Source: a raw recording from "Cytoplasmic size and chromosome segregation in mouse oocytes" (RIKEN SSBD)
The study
The authors artificially halve or double the cytoplasm of mouse oocytes, film controls alongside, and examine the acentrosomal spindle, the chromosomes and anaphase entry in meiosis I.

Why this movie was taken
It is one of many live recordings made to compare oocytes of different cytoplasmic size. Whether this oocyte is halved, doubled or a control was not recorded. Left panel: confocal fluorescence, a maximum projection of 11 planes 4 µm apart. The archive names no markers; green (EGFP channel) is probably spindle microtubules and magenta (mCherry channel) probably chromosomes, both inferred. Right panel: transmitted light, middle plane only. There are 200 frames, about 5.04 min apart, from 0 to 1003 min; the stage at the first frame is not recorded. Scale 0.119 µm per pixel, field 53 µm, so the whole oocyte may not be in view. Jumps of the whole field are probably the microscope re-centring. Images are smoothed, gamma 0.8, with fixed contrast per channel; bleaching is uncorrected. 17 frames are missing and black.

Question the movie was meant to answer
How do the spindle and chromosomes behave over time in meiosis I, and does this depend on the size of the cytoplasm?

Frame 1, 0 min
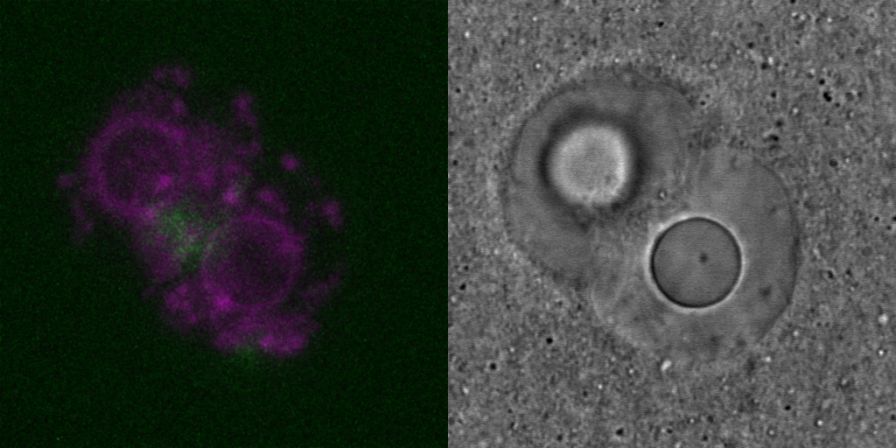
A fully grown mouse oocyte waits in prophase I with its duplicated, recombined chromosomes inside a large nucleus, the germinal vesicle. When maturation starts, Cdk1 activation breaks down that nucleus. Microtubules then grow from many acentriolar organizing centres and around the chromosomes, building a bipolar spindle without centrosomes. Kinetochores attach the paired homologues, and anaphase begins once the spindle checkpoint lets APC/C destroy securin and cyclin B. Cytoplasmic volume could matter because it sets how much spindle material is available and how far checkpoint and nuclear factors are diluted.

This cell is still before nuclear breakdown. It has two germinal vesicles, each about 24 µm across, smooth-edged and each holding one large round nucleolus. They press together in apparently continuous granular cytoplasm, so this is probably a doubled oocyte made by fusing two cells, carrying two chromosome sets. The presumed chromatin rings each nucleolus and forms clumps elsewhere in the nuclei; the rings fit the surrounded-nucleolus state of oocytes that are, in other work, transcriptionally quiet and competent to mature. The presumed microtubule signal gathers where the nuclei meet, with a fainter patch at the far edge of one nucleus. These are probably organizing centres at the nuclear surface; no spindle exists yet.

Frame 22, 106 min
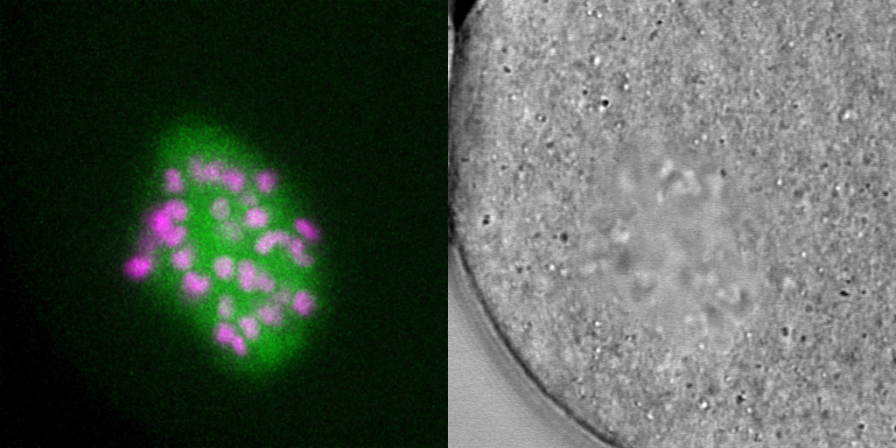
The oocyte has resumed meiosis: both nuclei have broken down and are pooling their chromosomes into one young spindle. The nuclei are still intact at 30 min. By 35 min their outlines are blurred, the nucleoli have shrunk to about half their width, and the chromatin is bright threads and tight rings around them. By 40–50 min neither nucleus nor nucleolus can be made out, and the chromosomes draw into a smaller cluster. Both nuclei go within about 10 min, a synchrony that fits a shared cytoplasm in which Cdk1 activity, probably, phosphorylates lamins and condensins in both.

The presumed microtubules are weak at 50 min and build up strongly from 71 min, probably driven by Ran-GTP around chromatin and by organizing centres. They now form one broad mass, about 30 µm long, that appears to exclude cytoplasmic granules. Some 25 to 30 chromosome bodies are distinguishable, more than the 20 bivalents of one oocyte, supporting a fused cell. They are scattered across the mass without a plate, so this resembles early prometaphase, with no clear poles yet.

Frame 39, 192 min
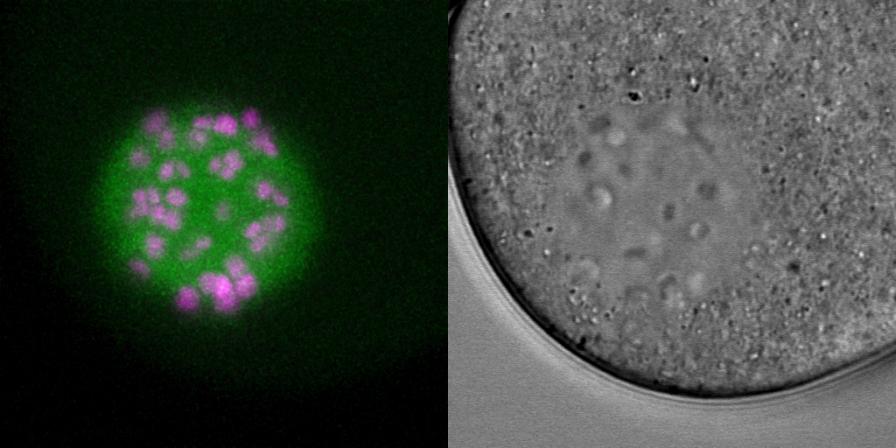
The oocyte reshapes its elongated microtubule mass into a near-round ball that still lacks clear poles, so it remains in prometaphase. The mass, longer than wide at 106 min, compacts by 121–136 min, is round by about 161 min and is now some 25 µm across, with a matching granule-poor zone in the cytoplasm. Self-organizing microtubules, gathered by motors and organizing centres, probably pull the joined material of the two nuclei into one structure.

From 121 to 161 min many chromosomes shift toward the outside of the ball, leaving a sparser core. In other mouse oocytes, chromosomes are likewise pushed to the surface of a microtubule ball and then form a prometaphase belt. Here a belt seen end-on is possible, but chromosomes also lie across the middle at 176 min. At 192 min they form small groups, with a dense cluster at one edge. Over 30 bodies are distinguishable, further supporting two chromosome sets. There is no metaphase plate or anaphase.

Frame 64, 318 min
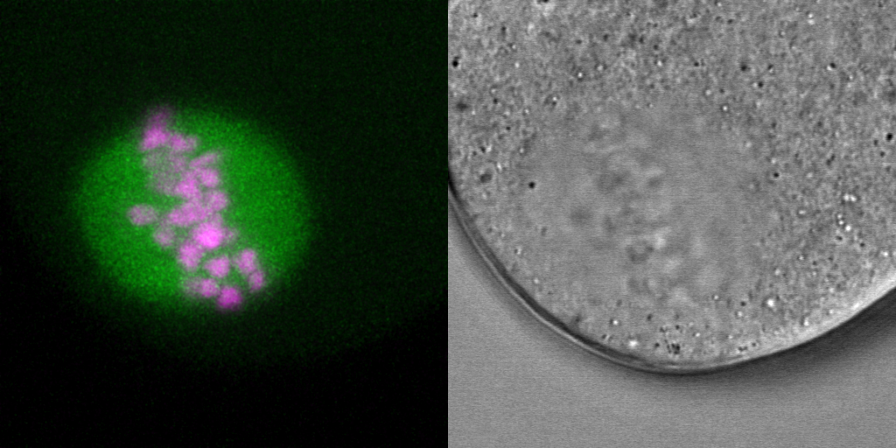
The oocyte gives its spindle an axis and gathers its chromosomes toward a metaphase plate, though alignment is incomplete. By 212 min the microtubule mass is oval, with much of the chromatin in an oblique, open ring. This favours the earlier idea of a prometaphase belt seen partly end-on. Outliers remain near one end through 252 min; by 277–297 min the chromosomes fill a broad central belt. At 318 min most form an oblique band about 24 µm long and 8 µm wide across a spindle about 28 µm long, with one body still about 7 µm to one side.

Motors probably sort the microtubules into two opposed arrays, while kinetochores replace unstable attachments until homologues are pulled both ways. The abrupt final narrowing may partly be spindle rotation. The spindle ends remain broad, as in early barrel-shaped oocyte spindles. No homologues separate; misaligned chromosomes could keep the checkpoint active, but this movie cannot show that directly.

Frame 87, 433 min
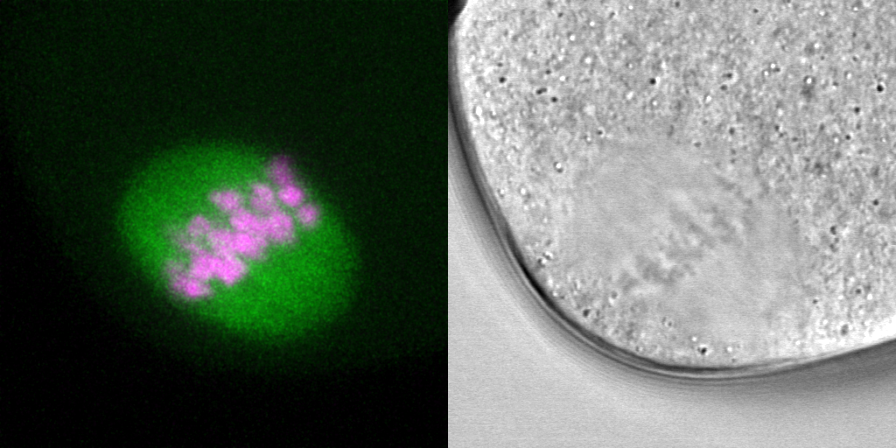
The oocyte brings its chromosomes to a metaphase plate, then holds the bipolar spindle in metaphase I while the spindle turns. By 338 min the central chromosomes form a band only about 5 µm wide, with a few bodies still off-line at its outer end. This supports true biorientation, with kinetochores on homologues pulled toward opposite poles.

Between 358 and 433 min the plate swings by roughly 80° in view, so the spindle axis goes from pointing toward the nearest cortex to lying more nearly along it. Actin-driven forces or cytoplasmic flow may turn it, although movement of the whole oocyte is not excluded. At 393 min the band is broader, with streaks along the spindle axis, then tightens by 413 min. An oblique view is likely, perhaps with stretched bivalents.

At 433 min the spindle is about 30 µm long with rounded, poorly focused ends, and the plate remains uneven. No homologues have separated, some 6.5 h after nuclear breakdown, so APC/C has probably not yet triggered separase.

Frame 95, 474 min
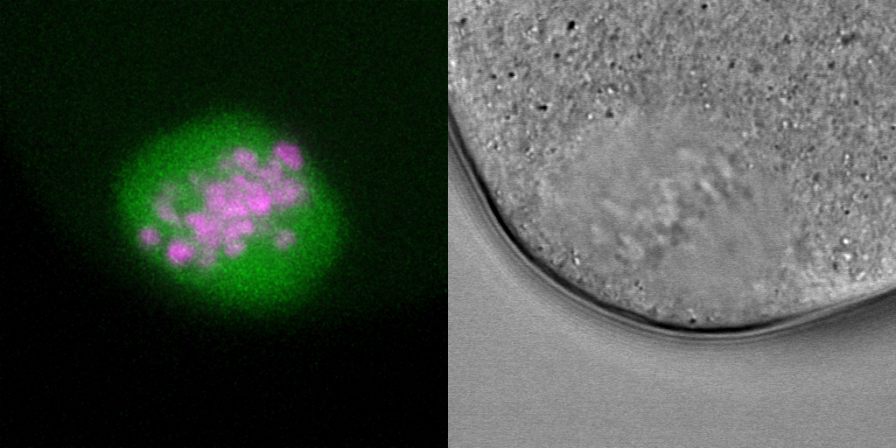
The oocyte stays in metaphase I. Its chromosomes are still held as one set at the spindle equator, but the order of that set is not steady. The plate is compact at 449 min, spreading over about 9 µm along the spindle axis, then loosens by 459 min. By 474 min it spreads over about 12 µm, with several bodies at its edges and one clearly offset toward the pole nearer the cortex.

The microtubule mass also looks shorter and rounder, about 27 µm long, so the spindle is probably tilting toward the viewer and showing its plate obliquely. Some chromosomes may really be slipping out of line as attachments are released and remade; a projection cannot separate the two.

The loosening is not anaphase, because no two groups move apart. About 7 h after nuclear breakdown, cohesin probably still joins the homologues. The gap between spindle and cortex narrows by only about 1 µm, from some 3.5 to 2.5 µm, too little to tell a slow approach to the site of polar body extrusion from tilt.

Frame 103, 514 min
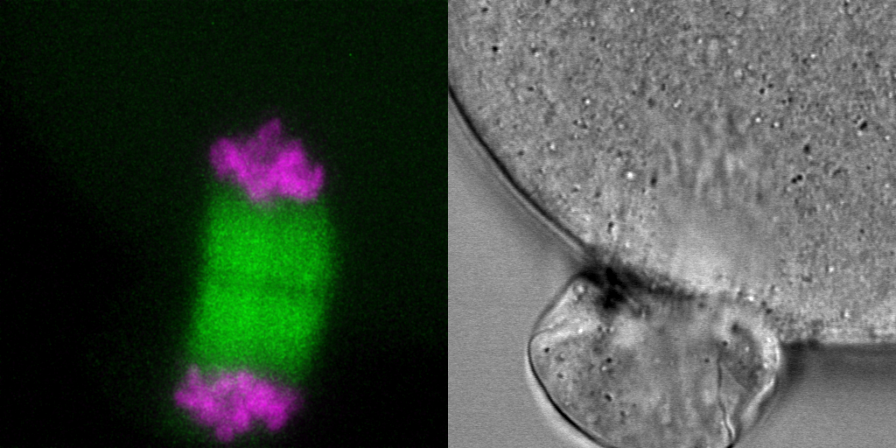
The oocyte enters anaphase I and pushes one set of chromosomes into a forming polar body. Paired chromosome bodies persist through 494 min; at 499 min they are smaller and more numerous, probably homologues just parting along an oblique axis. The break is then abrupt: by 504 min two sets already lie about 18 µm apart and a bulge about 25 µm wide stands out from the cortex. They are 24 µm apart at 509 min and 28 µm at 514 min, with no laggards visible in the midzone. Checkpoint silencing has presumably let APC/C destroy securin and cyclin B, and separase cut cohesin along the chromosome arms, roughly 7.7 h after nuclear breakdown. The clean split favours tilt as the main cause of the loosened plate at 474 min.

While the sets part, the spindle axis swings by roughly 30° in view within 5 min and by about 50° within 10, ending across the cortex, so one set is carried into the bulge; a tilt in depth may contribute. The spindle narrows to about 14 µm between the sets. The dark line across its middle, sharper at 514 min, is probably antiparallel overlap packed with crosslinkers that exclude the label; in other mouse oocytes Prc1 gathers at the anaphase midzone [PMC7253481]. It matches the polar body's neck, where an actomyosin ring is probably constricting; abscission is not shown. The bulge reaches about 29 µm.

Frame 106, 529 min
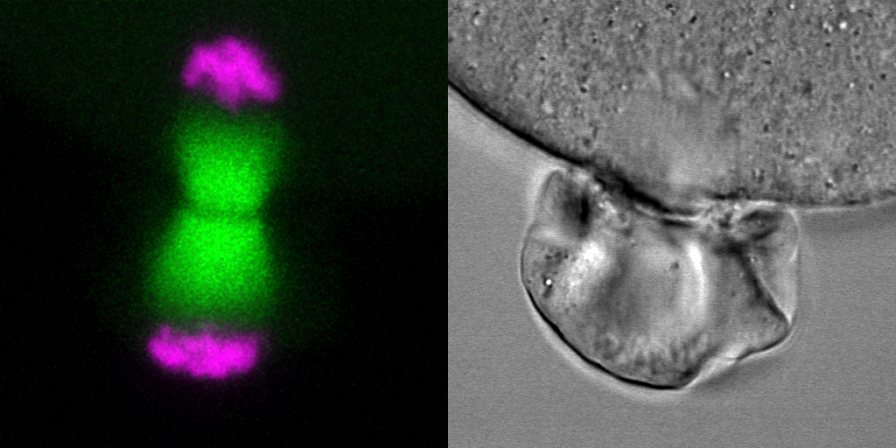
The oocyte moves from late anaphase I into cytokinesis, pinching the polar body's neck while the spindle drives the two chromosome sets further apart. They go from about 28 to 33.5 µm apart, at a slowing pace. This fits anaphase B, in which antiparallel microtubules probably slide apart in the midzone.

The midzone narrows fastest by 519 min, from about 14 to 11 µm, then keeps narrowing more slowly, to under 9 µm at 529 min. A contractile actomyosin ring is probably compressing it. The waist coincides with the dark midline and the base of the polar body, supporting the earlier reading. Microtubule signal intensifies beside the midline but fades near the chromosomes, leaving gaps by 529 min. Bundling into a central spindle, with loss of fibres near the poles, would explain both.

Each chromosome set tightens into a compact clump, with no laggards visible. The polar body, about 33 µm wide, becomes lobed and folded, probably from uneven cortical contraction. Microtubules still cross the neck, so abscission is not shown.

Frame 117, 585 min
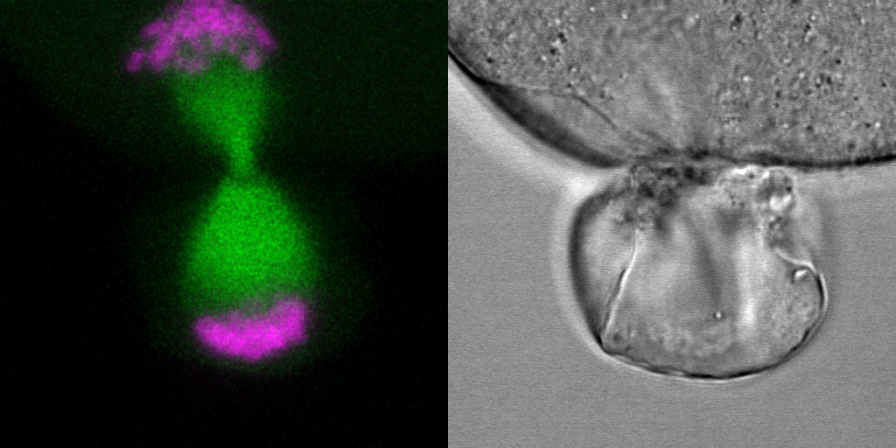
The oocyte nearly closes the polar body's neck, and its central spindle is squeezed into a midbody-like bridge. The waist narrows from under 9 to about 7 µm by 554 min, barely changes to 565, then falls to about 6 at 575 and about 3 or less at 585 min. A contractile actomyosin ring is probably compacting the bundled microtubules, leaving two opposed cones. The dark midline persists to 575 min but cannot be resolved at 585. Microtubules still cross the neck, so abscission is not shown.

The chromosome sets stay about 33 µm apart until 565 min, then gain about 2 µm as the neck closes, so anaphase B is nearly finished. From about 570 min the oocyte's set spreads, reaching about 17 µm across by 585 min, and resolves into separate bodies, while the polar body's stays a compact crescent. Microtubules fill back in beside the oocyte's chromosomes by about 565 min and beside the polar body's by 585 min, while the central spindle itself dims from 575 min. This may be the start of remodelling toward meiosis II, with Cdk1 rising again, though tilt could contribute. The polar body folds most deeply near 554 min, then rounds up as cortical contraction probably relaxes.

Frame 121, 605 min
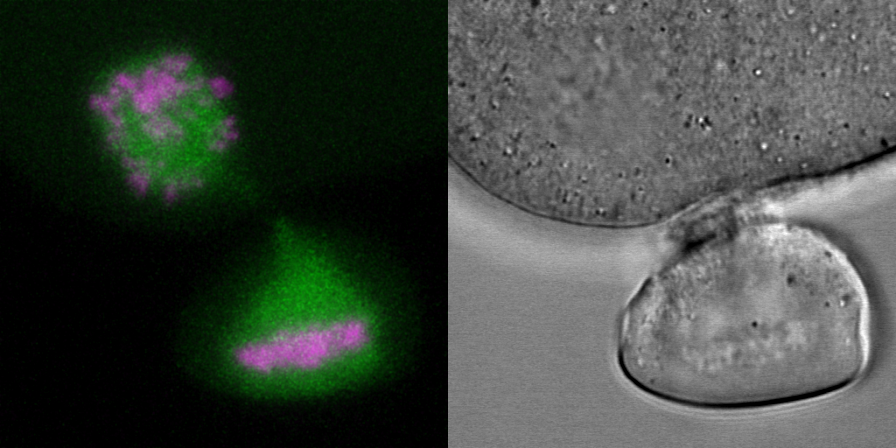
The oocyte dismantles its half of the anaphase spindle and starts to reorganise around the chromosomes it kept, which fits entry into meiosis II. Its microtubule cone dims first, by 590–595 min, and only a faint tail reaches the neck by 605 min. Meanwhile microtubules fill in among the chromosomes, which spread from a cap into a ball about 17 µm across, with many bodies at its rim. No nucleus forms, so Cdk1 is probably rising again and chromatin is nucleating a new spindle. This supports the remodelling suggested at 585 min, though the ball may partly be an end-on view.

The ball also swings out of line with the neck, suggesting the old spindle no longer holds it there. The bridge signal is almost lost, but abscission cannot be judged.

The polar body keeps a dimmer cone longer. Its chromosomes flatten from a crescent into a plate-like band about 15 µm long, with microtubule signal now on both sides, perhaps a spindle forming there too. Its surface becomes smooth by 595 min, probably as contractility falls.

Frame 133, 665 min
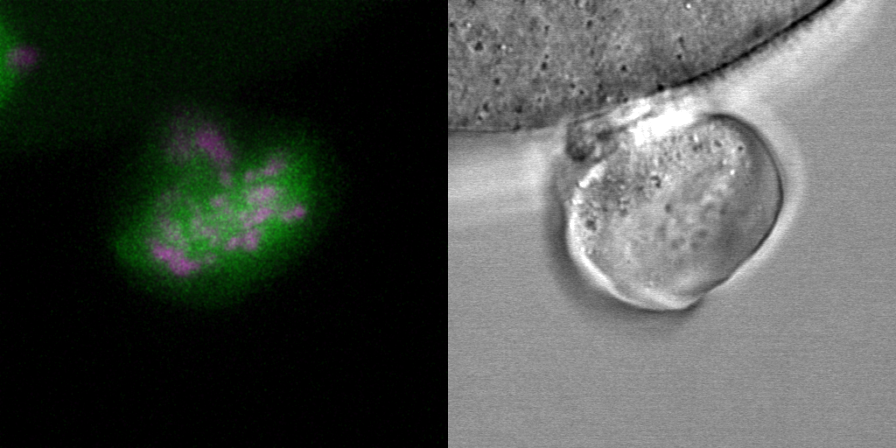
Both products of the first division keep their chromosomes condensed and assemble microtubules around them, with no nucleus in either. The oocyte turns its ball into an oval spindle by 615–625 min, at least 25 µm long and about 17 µm wide. Its ends extend beyond the chromosomes, which stay scattered as separate bodies to 655 min, without a plate. This supports a meiosis II spindle in prometaphase, probably driven by rising Cdk1 and Ran-GTP, before it mostly leaves the field.

The polar body loses its old cone and bridge signal by 615 min, which fits abscission but does not prove it. Its chromosome band then bends, loosens and spreads; by 665 min most bodies scatter through an oval microtubule mass about 25 µm long, with a cluster left toward the neck. The band at 605 min was therefore not a stable metaphase plate. Polar-body rolling, suggested by its changing outline, may add to the apparent scatter. It probably inherited enough cytoplasm and Cdk1 activity to start its own spindle.

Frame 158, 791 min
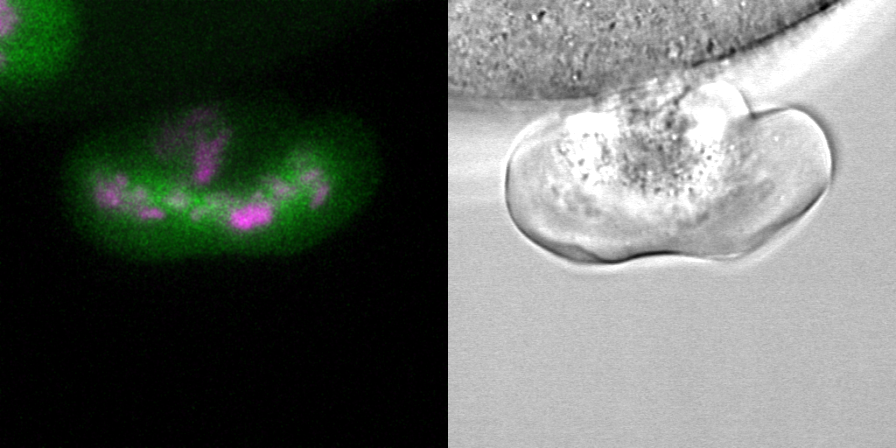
The polar body stretches with its microtubule mass, but it does not line up or divide its chromosomes. The cell lengthens from about 26 to 35 µm, mostly by 706 min, and reaches about 38 µm at 791 min. Its microtubules, oval at 665 min, become a narrow, bent band about 31 µm long that pushes granules into the hollow beside the neck. Microtubule growth or sliding against a slack cortex could drive this, although rolling may also bring the long axis into view.

From 685 min the chromosomes lie in groups along the band. Two main groups dominate through 771 min, but they do not move steadily apart, and bodies fill the gap again at 791 min, so this is not anaphase. Poor pole focus and unstable kinetochore attachments probably prevent a plate. The cluster toward the neck stays outside the band, probably unattached.

The oocyte's spindle leaves the field and partly returns from 751 min, its chromosomes still condensed; its alignment cannot be judged.

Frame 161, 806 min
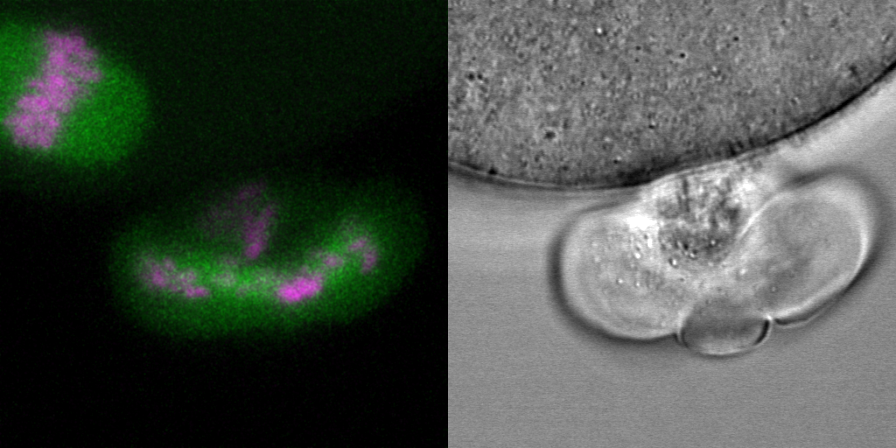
The oocyte has brought its retained chromosomes to a metaphase plate, so its meiosis II spindle is now bipolar. The plate comes into view only as the field shifts, so alignment was completed unseen between the scattered state at 655 min and about 801 min. At 806 min the chromosomes form one uneven band about 13 µm long and 5 µm wide, with microtubules on both sides. The spindle axis lies roughly along the nearby cortex, as in other mouse eggs, where actin holds the spindle there. Sister kinetochores are probably attached to opposite poles, and Emi2 probably restrains APC/C, but arrest cannot be judged from so short a view.

The polar body does not change its chromosome arrangement: groups remain scattered along the bent microtubule band, with the neck-side cluster still outside it. Both products condensed their chromosomes, yet only the oocyte aligned them, probably because the polar body lacks a well-organised spindle. The bulge on the polar body's outer side may be a bleb, but a focus shift could have revealed it.

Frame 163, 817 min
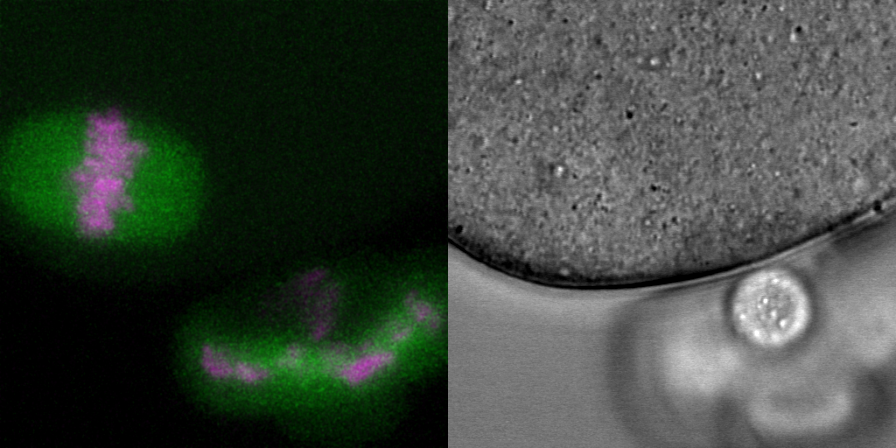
The oocyte holds its meiosis II chromosomes in a single metaphase plate, now seen with nearly the whole spindle in view. The barrel-shaped spindle is at least 24 µm long and 16 µm wide, with broad, poorly focused ends. The plate is about 15 µm long and 6 µm wide, with uneven edges and no sister separation. Steady tension on sister kinetochores while APC/C is restrained would explain this, but 11 min cannot establish arrest. The plate turns by roughly 15° and the polar body's band turns the same way, so movement of the whole oocyte probably accounts for much of it.

The polar body keeps its scattered chromosome groups. A change of focal plane reveals a round, granular body about 9–10 µm wide beside the neck, overlapping the neck-side chromosome cluster, where microtubule signal is weak. That cluster may therefore sit in a separate lobe or fragment, refining the earlier view that it was simply unattached. The outer bulge persists with faint label, supporting a real bleb.

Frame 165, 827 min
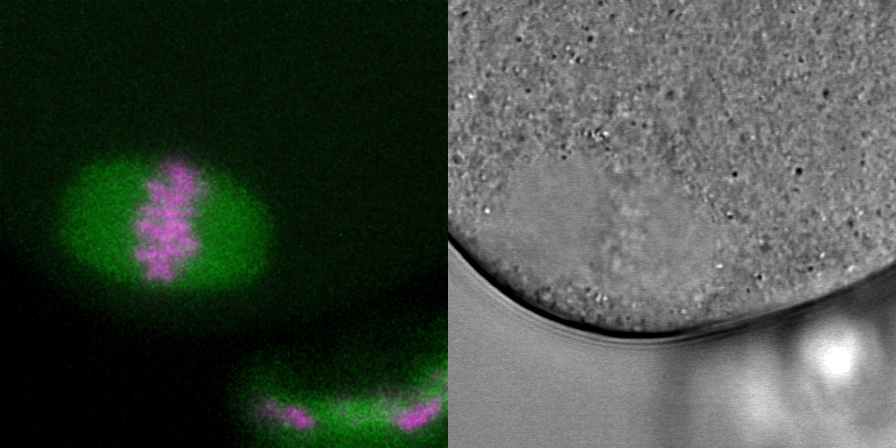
The oocyte holds its chromosomes at the meiosis II equator with no sister separation. The whole spindle is now in view: about 25 µm long and 16 µm wide, barrel-shaped, with broad ends, so the lower limits given at 817 min were close to its full size. Its plate keeps its length and uneven edges, consistent with biorientation, although the short view still cannot establish arrest.

As the focal plane reaches the spindle, its two halves appear as smooth areas without granules, divided by a textured strip where the chromosomes lie. Dense microtubules probably exclude organelles from both halves. A granular layer a few micrometres thick separates the spindle from the cortex, so it lies near the surface without touching it in this plane.

The polar body shows no new chromosome movement. Its neck-side cluster fades as the round body beside it defocuses, while the band's groups stay visible. This points to a lost depth rather than lost chromatin, and modestly supports a separate lobe.

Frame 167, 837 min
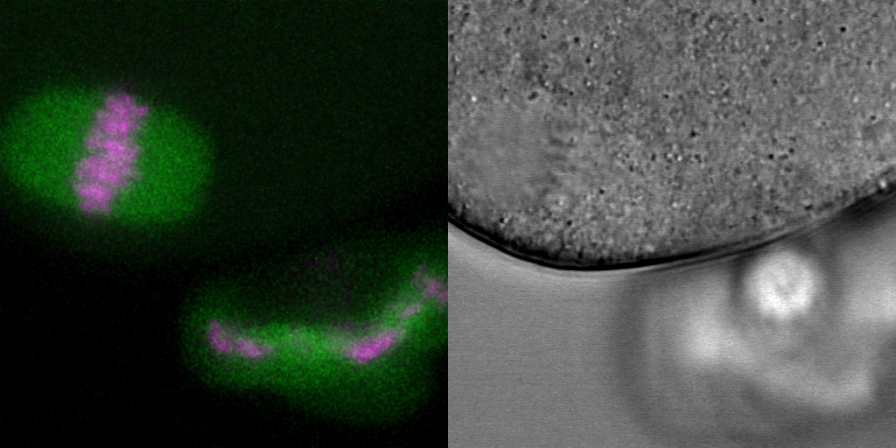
The oocyte keeps its meiosis II chromosomes at the spindle equator, and nothing in these 10 min suggests anaphase. The plate stays about 14–15 µm long and 5–6 µm wide. Some chromosomes jut from one face at 832 min, but the edge tightens again by 837 min. That is probably a small oscillation or a change of view, with sisters still under balanced tension.

The spindle keeps its size, yet only the half farther from the polar body still shows as a granule-free area by 837 min, while granules fill the other half. The spindle axis is therefore probably tilted in depth, with the focal plane leaving one half, rather than that half disassembling, since its microtubule signal persists.

The polar body still does not align its chromosomes: separate groups remain strung along the bent microtubule band. The granular round body beside the neck comes back toward focus, and faint chromatin signal reappears there in a microtubule-poor area. This supports lost depth at 827 min and, modestly, a separate lobe or fragment.

